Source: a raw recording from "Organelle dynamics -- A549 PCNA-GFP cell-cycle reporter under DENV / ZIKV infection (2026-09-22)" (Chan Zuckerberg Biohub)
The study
Live A549 human lung adenocarcinoma cells, endogenously tagged with PCNA-GFP, were left uninfected or infected with Dengue or Zika virus at MOI 5 (70,000 cells seeded per well) and imaged in 3D on the mantis label-free and light-sheet microscope. PCNA marks DNA replication foci and serves as a cell-cycle (S-phase) reporter.

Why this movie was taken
It is one of 28 uninfected control fields, filmed for comparison with 28 Dengue and 28 Zika fields; it was not chosen for what it shows and may be uneventful. No virus was added to this well. Left panel: PCNA fluorescence (white), an archive projection that may not span the full cell depth, reduced in size, gamma 0.55, fixed contrast; the brightest parts can saturate. Right panel: label-free phase of the same field, one plane. 0.227 µm per pixel; 91 frames, 30 min apart, from 3 h to 48 h after the other wells were infected. No channel reports infection, and the virtual-stain channels are not shown. Bleaching, drift and focus are uncorrected. Fields of one well can overlap, so they are not independent replicates.

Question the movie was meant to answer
How do PCNA signal, cell-cycle state and cell appearance behave over about two days without infection?

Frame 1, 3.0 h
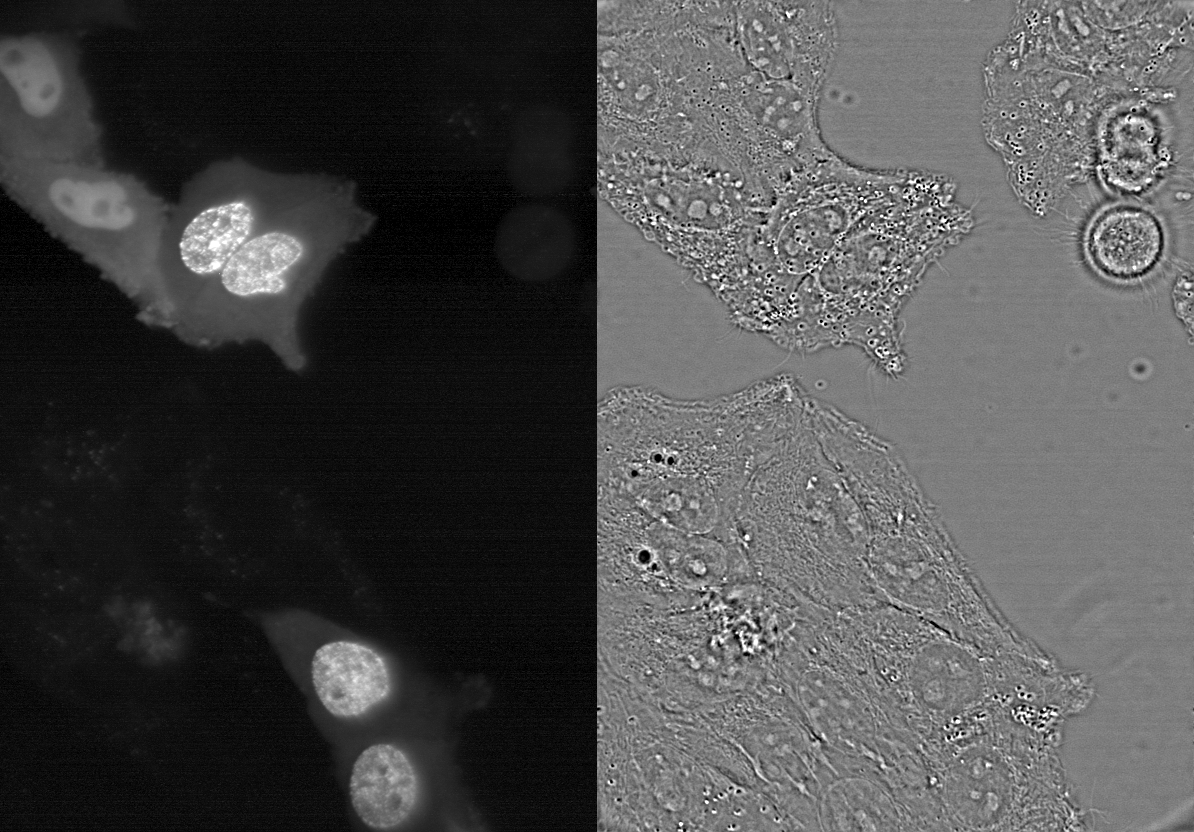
These are A549 lung carcinoma cells growing as spread epithelial islands with open substrate between them, which leaves them room to migrate and divide. Their PCNA is a ring-shaped clamp that, as known from other work, is loaded onto DNA to hold polymerases at replication forks. It is diffuse in the nucleus in G1 and G2, gathers into foci in S phase, and disperses through the cell at mitosis. This uninfected well asks how that cycle runs for two days without virus.

The cells are out of step with one another. Two abutting nuclei in the upper island are both replicating but look unequally advanced: the upper one carries coarse, separate PCNA clusters, probably late S phase, while its neighbour's foci are finer and denser. Such different stages favour two separate cells, although no boundary between them is clear yet. Two nuclei in the lower island also have fine, dense foci, suggesting an earlier S-phase stage. Two upper-left nuclei hold smooth PCNA excluded from nucleoli, fitting G1 or G2, which one frame cannot separate.

Many cells visible in phase have almost no nuclear PCNA-GFP, so they probably lack the tag or express little, and cannot be staged. At the right, a rounded cell with fine fibres around it and a rounded doublet are probably dividing, although one frame cannot exclude detachment or death.

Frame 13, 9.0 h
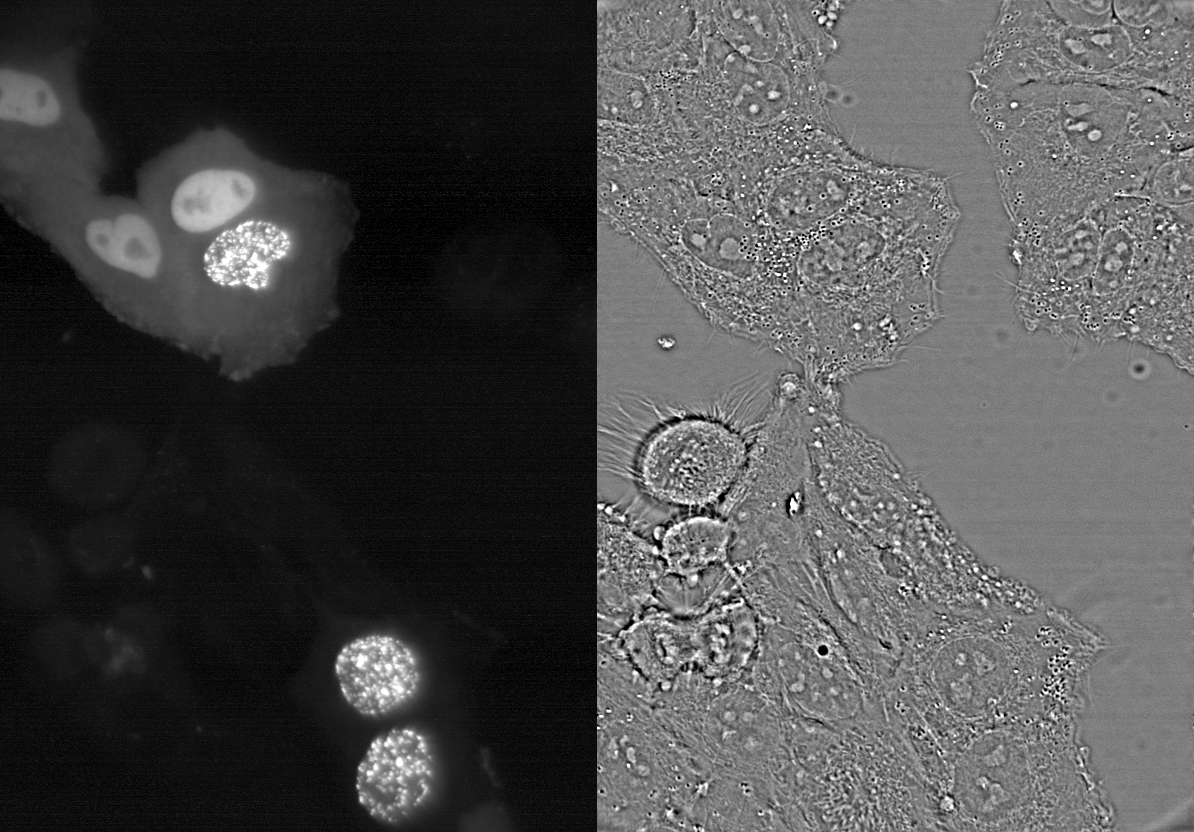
Replication has finished in one nucleus and is advancing in three others. The upper nucleus of the abutting pair kept coarse PCNA foci until 4 h, then was smooth but for a few specks by 4.5 h and has stayed so, fitting unloading of clamps as S phase ends and G2 begins. Its neighbour goes on replicating, with foci still coarsening at 9 h. That lag of more than 4 h supports two separate cells, since nuclei sharing cytoplasm usually replicate nearly in step.

The two lower nuclei shift from fine to large, discrete foci, mostly after 7 h, as expected when replication moves toward late-replicating heterochromatin. The upper-left nuclei stay smooth, so neither visibly enters S phase.

Cells without visible nuclear PCNA are dividing around them. The rounded right-hand cell was two rounded bodies by 3.5 h and two flat cells side by side by 4 h, so it was in mitosis, not dying. In the lower island one cell was round on retraction fibres at 4.5 h and another at 6.5 h; each was flat again half an hour later, which fits rapid mitosis although cleavage was not seen. More cells there round between 8 and 9 h: one trails retraction fibres and is probably mitotic, and the paired bodies below it may be dividing.

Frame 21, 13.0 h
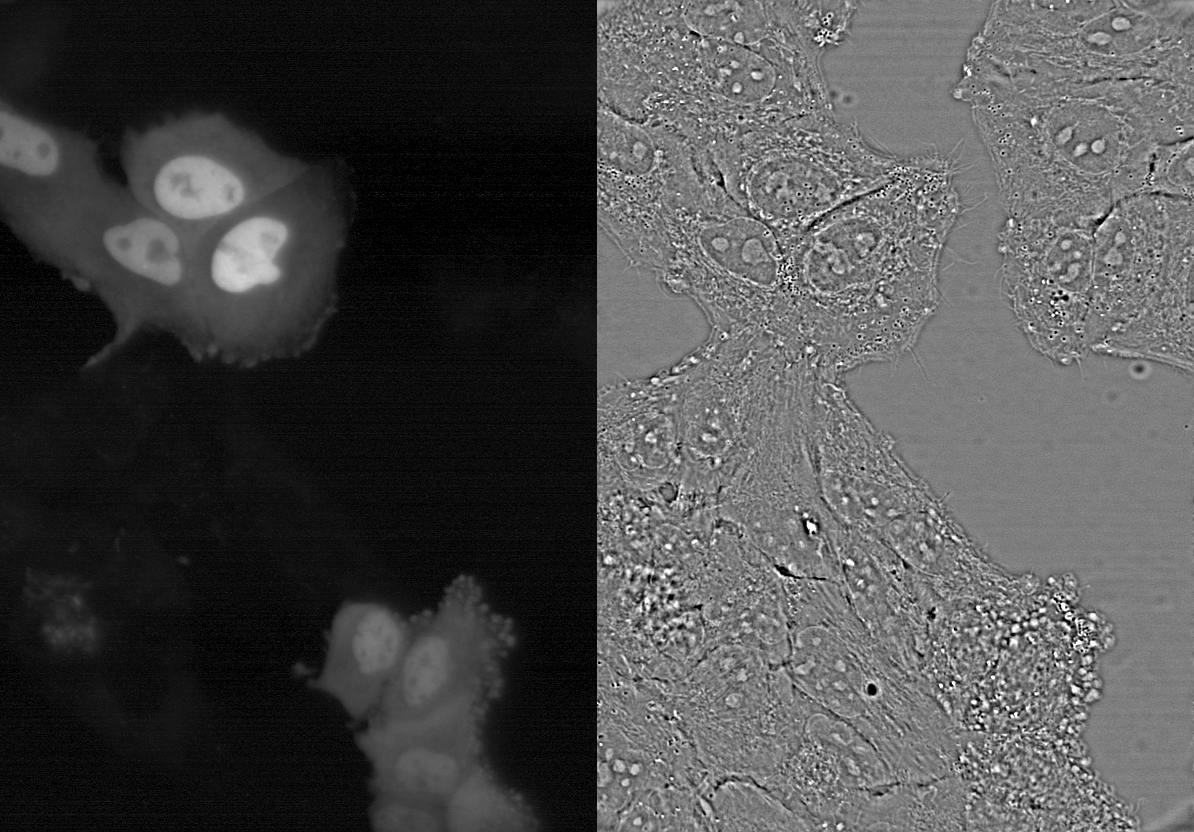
The two lower cells have run from the end of replication through division, closely in step. Their PCNA foci dissolved by 9.5 h in the lower nucleus and by 10 h in the other, apart from a few last specks, as clamps came off finished DNA. In the lower cell, PCNA spread through a rounding cell by 11.5 h, indicating nuclear envelope breakdown; the other followed by 12 h, so both had a G2 of only about 2 h. At 12 h both cells are round, each with a thin PCNA-poor bar, probably aligned metaphase chromosomes, and by 12.5 h both have split into blebbing bodies. By 13 h PCNA already stands above the cytoplasm in at least three re-forming nuclei, probably early-G1 daughters, half an hour after cleavage. Their blebbing margins probably reflect post-mitotic respreading.

The upper pair behaves differently. The second nucleus became smooth by 10.5 h, and a clear boundary now separates the two, so they are separate cells. The first has stayed smooth since 4.5 h without dividing, so its G2 is probably prolonged or arrested.

The cells that rounded at 9 h have flattened, leaving side-by-side nuclei, supporting division there too.

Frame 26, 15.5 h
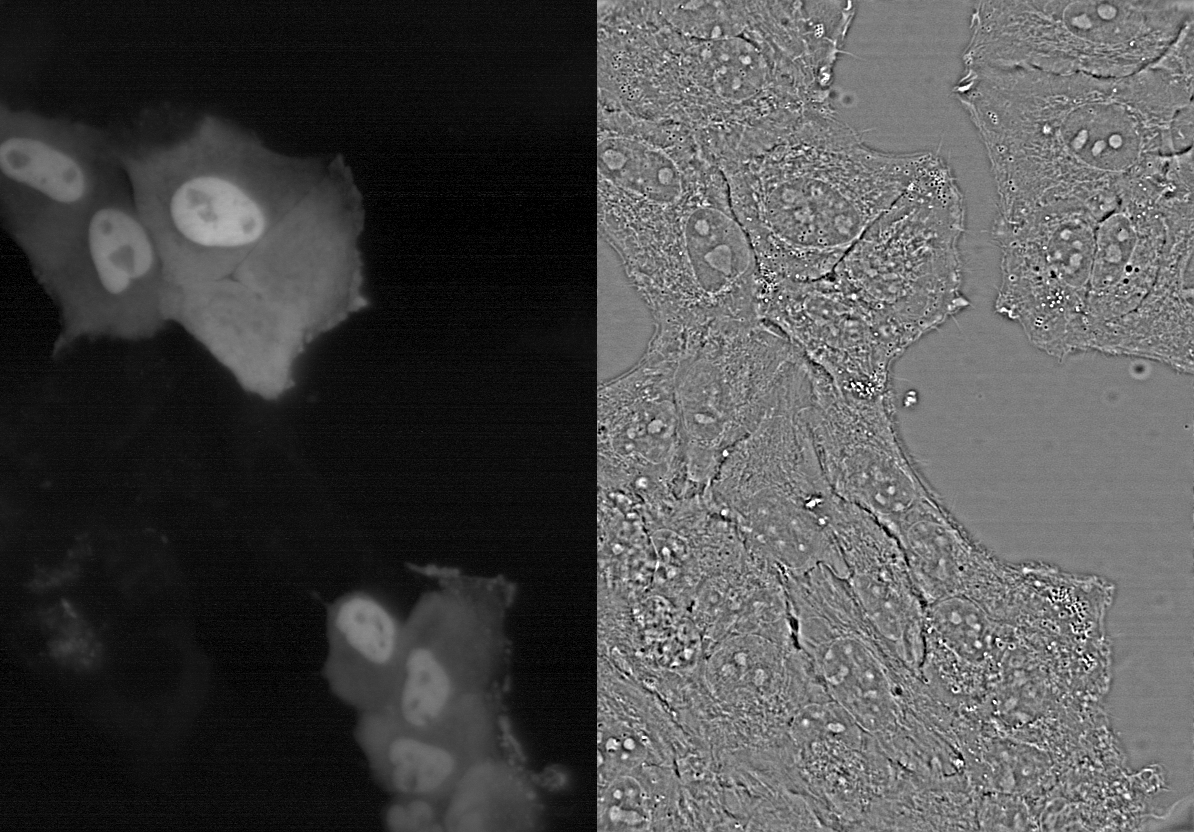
The second cell of the upper abutting pair has now divided, about 4 h after its last replication foci dissolved, so its G2 was roughly twice as long as in the lower cells. Its lobed nucleus still held concentrated PCNA at 14 h. By 14.5 h the cell was round and tethered by retraction fibres, with PCNA spread throughout except for a thin darker bar, probably chromosomes aligned at metaphase and excluding the protein. Two daughters were respreading by 15 h, so envelope breakdown through cleavage took less than an hour. At 15.5 h they are flat, but PCNA remains nearly uniform across each, suggesting nuclear import lags behind respreading.

The older lower daughters show the next step: three nuclei now stand out from the cytoplasm with PCNA-excluding nucleoli, and their blebbing has largely subsided, as expected in early G1. The first upper cell has stayed smooth and undivided for over 10 h, strengthening the case for a prolonged or arrested G2. The two upper-left nuclei still show no foci.

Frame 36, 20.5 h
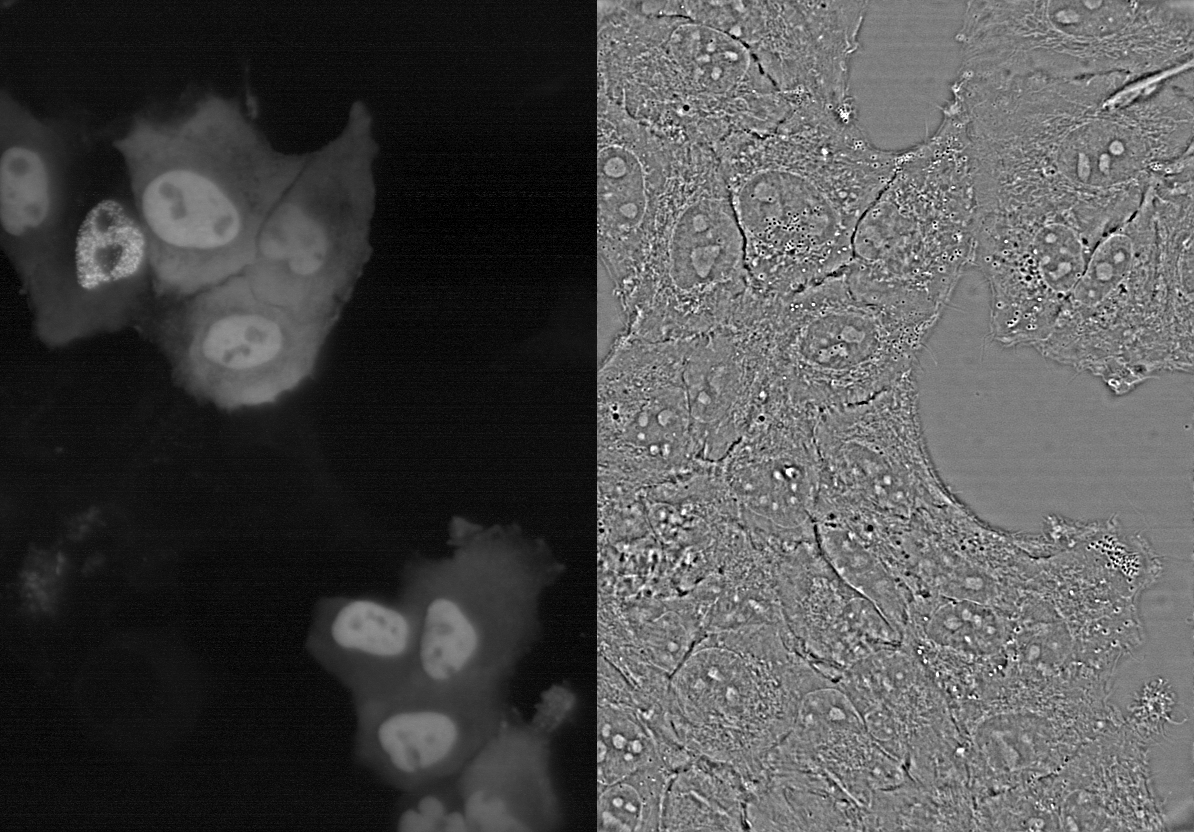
One of the two upper-left cells has entered S phase. Its nucleus was smooth at 18 h, but by 18.5 h PCNA foci filled the nucleoplasm outside the nucleoli and stayed widespread through 20.5 h, as expected when origins fire and clamps load from the soluble pool. Its long smooth state was therefore most likely G1, lasting at least 15 h. Its neighbour remains smooth and unstaged.

The newest upper daughters are rebuilding nuclear PCNA. Their nuclei were barely distinct at 16.5 h, exceeded the cytoplasm modestly by 18 h and clearly, at about 1.6 to 1.7 times, by 19-20.5 h, with the lower sister ahead. Accumulation thus takes hours, far longer than respreading. The other nucleus is lobed and fills more slowly. The three older lower daughters show no foci about 8 h after division, consistent with G1. The first upper cell stays smooth, still fitting prolonged G2.

Spreading cells have also bridged the gap between the upper and right islands, narrowing the open substrate.

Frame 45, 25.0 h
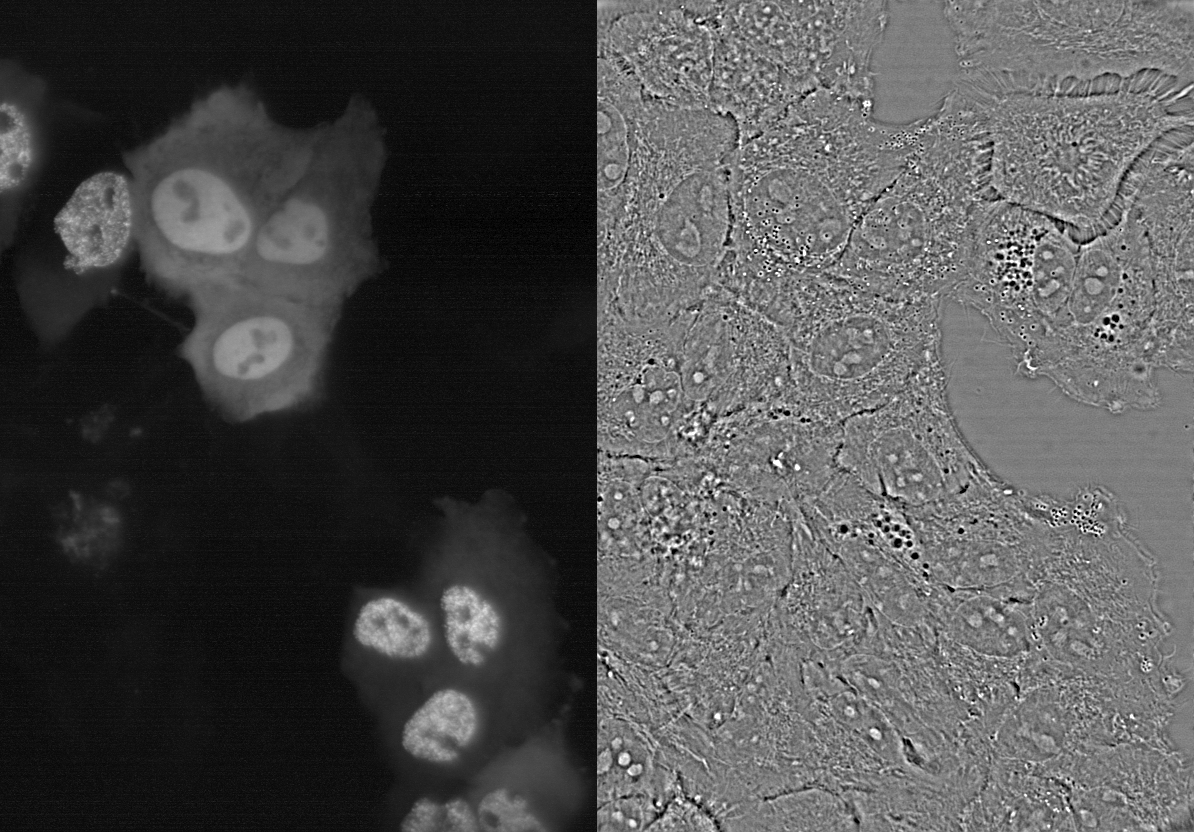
Several cells have passed from G1 into S phase. The three lower daughters were still smooth at 22 h; PCNA foci filled the left and lowest nuclei by 22.5 h and the right one by 23 h, and they persist. These cells therefore began replicating about 10 h after their mitoses, and close together, which fits two mothers that divided within half an hour of each other. The unstaged upper-left cell also gained foci between 22 and 23 h, so its smooth state was most likely G1 lasting at least 19 h. The spread in G1 length, about 10 h against 19 h or more, probably reflects variable commitment to S phase. Its neighbour still replicates at least 6 h after starting.

The newest upper daughters remain in apparent G1, the lobed nucleus having filled further with PCNA. The first upper cell, smooth for 20 h, still fits arrested G2.

Cells without visible PCNA cycle too: one in the lower island drew back from its neighbours at 21.5-22 h and was flat by 22.5 h, and one at the upper left rounded at 23.5 h and apparently split by 24 h. At 25 h another, at the right, has retracted on fibres and lost its distinct nucleoli, so it is probably entering mitosis.

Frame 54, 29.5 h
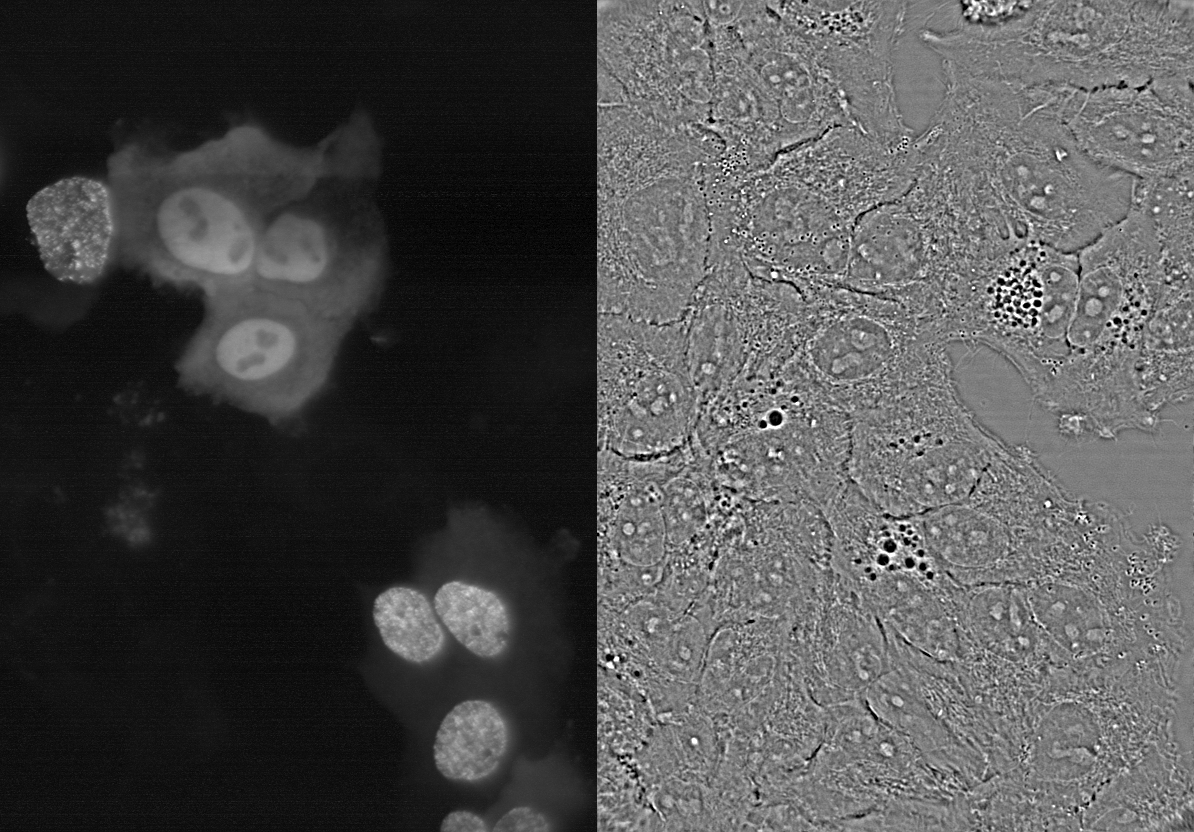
Replication is advancing in every tagged cell still in view that had entered S phase. The remaining upper-left nucleus held fine, dense PCNA foci through about 27 h; by 29-29.5 h it has larger, brighter ones, some along its edge, as expected when early forks finish and clamps concentrate on late-replicating heterochromatin. Its neighbour has left the field. The three lower daughters are at least 6.5 h into S phase; their PCNA has become more evenly granular and their irregular nuclei have swollen into smooth ovals, probably reflecting growth as DNA content rises.

The newest upper daughters show no foci 14 h after division, so G1 already outlasts the lower daughters' 10 h. The undivided upper cell, 25 h without foci, has a nucleus of about 300 µm² against about 190 µm² in the lower sister. That fits a G2-like DNA content but does not prove it, because the same nucleus also measured about 190 µm² at 10.5 h, hours after it finished replicating, so spreading has enlarged it since.

The retracted right-hand cell was round on fibres at 25.5 h and flat by 26 h, and two flat nuclei now lie nearby, favouring division, although cleavage was not seen. Spreading cells have further narrowed the open gaps.

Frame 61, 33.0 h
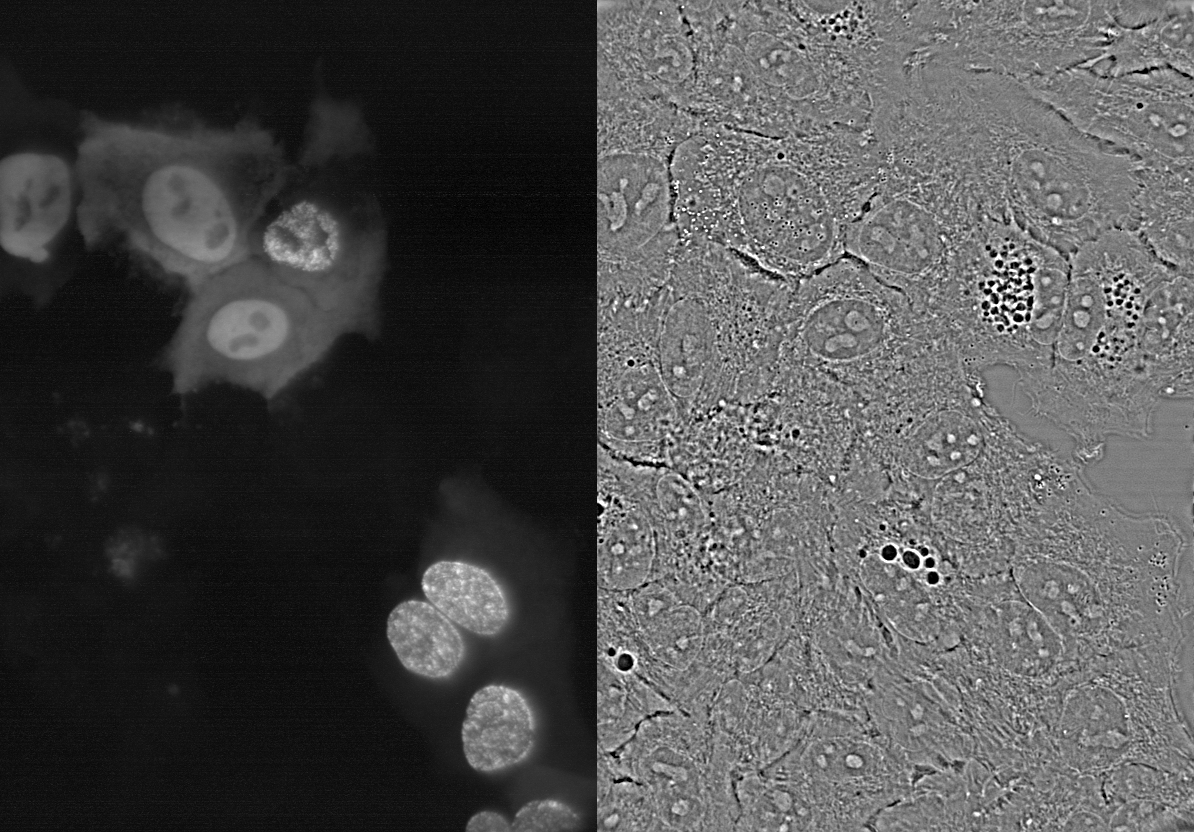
Two tagged cells have crossed S-phase boundaries in opposite directions. The upper-left nucleus still held coarse PCNA foci at 31 h, only a few by 32 h and none by 32.5 h, as expected when the last clamps unload and PCNA returns to a diffuse, nucleolus-excluding pool; it has probably entered G2. A small protrusion on its edge may be a nuclear bleb.

The lobed upper daughter went from smooth at 31 h to packed foci at 32 h, with dark gaps between them, so its soluble PCNA has probably been drawn onto DNA. Its G1 lasted about 17 h. Its sister, which refilled with PCNA sooner, remains smooth, so import rate did not set the order of S-phase entry.

The three lower daughters' foci are coarser and partly edge-lining after at least 10 h, fitting later S phase. The undivided upper cell is unchanged, now 28 h without foci.

A cell without visible PCNA rounded at 32.5 h and was flat by 33 h, suggesting rapid division, though cleavage was not seen. Spreading cells have covered the upper gap.

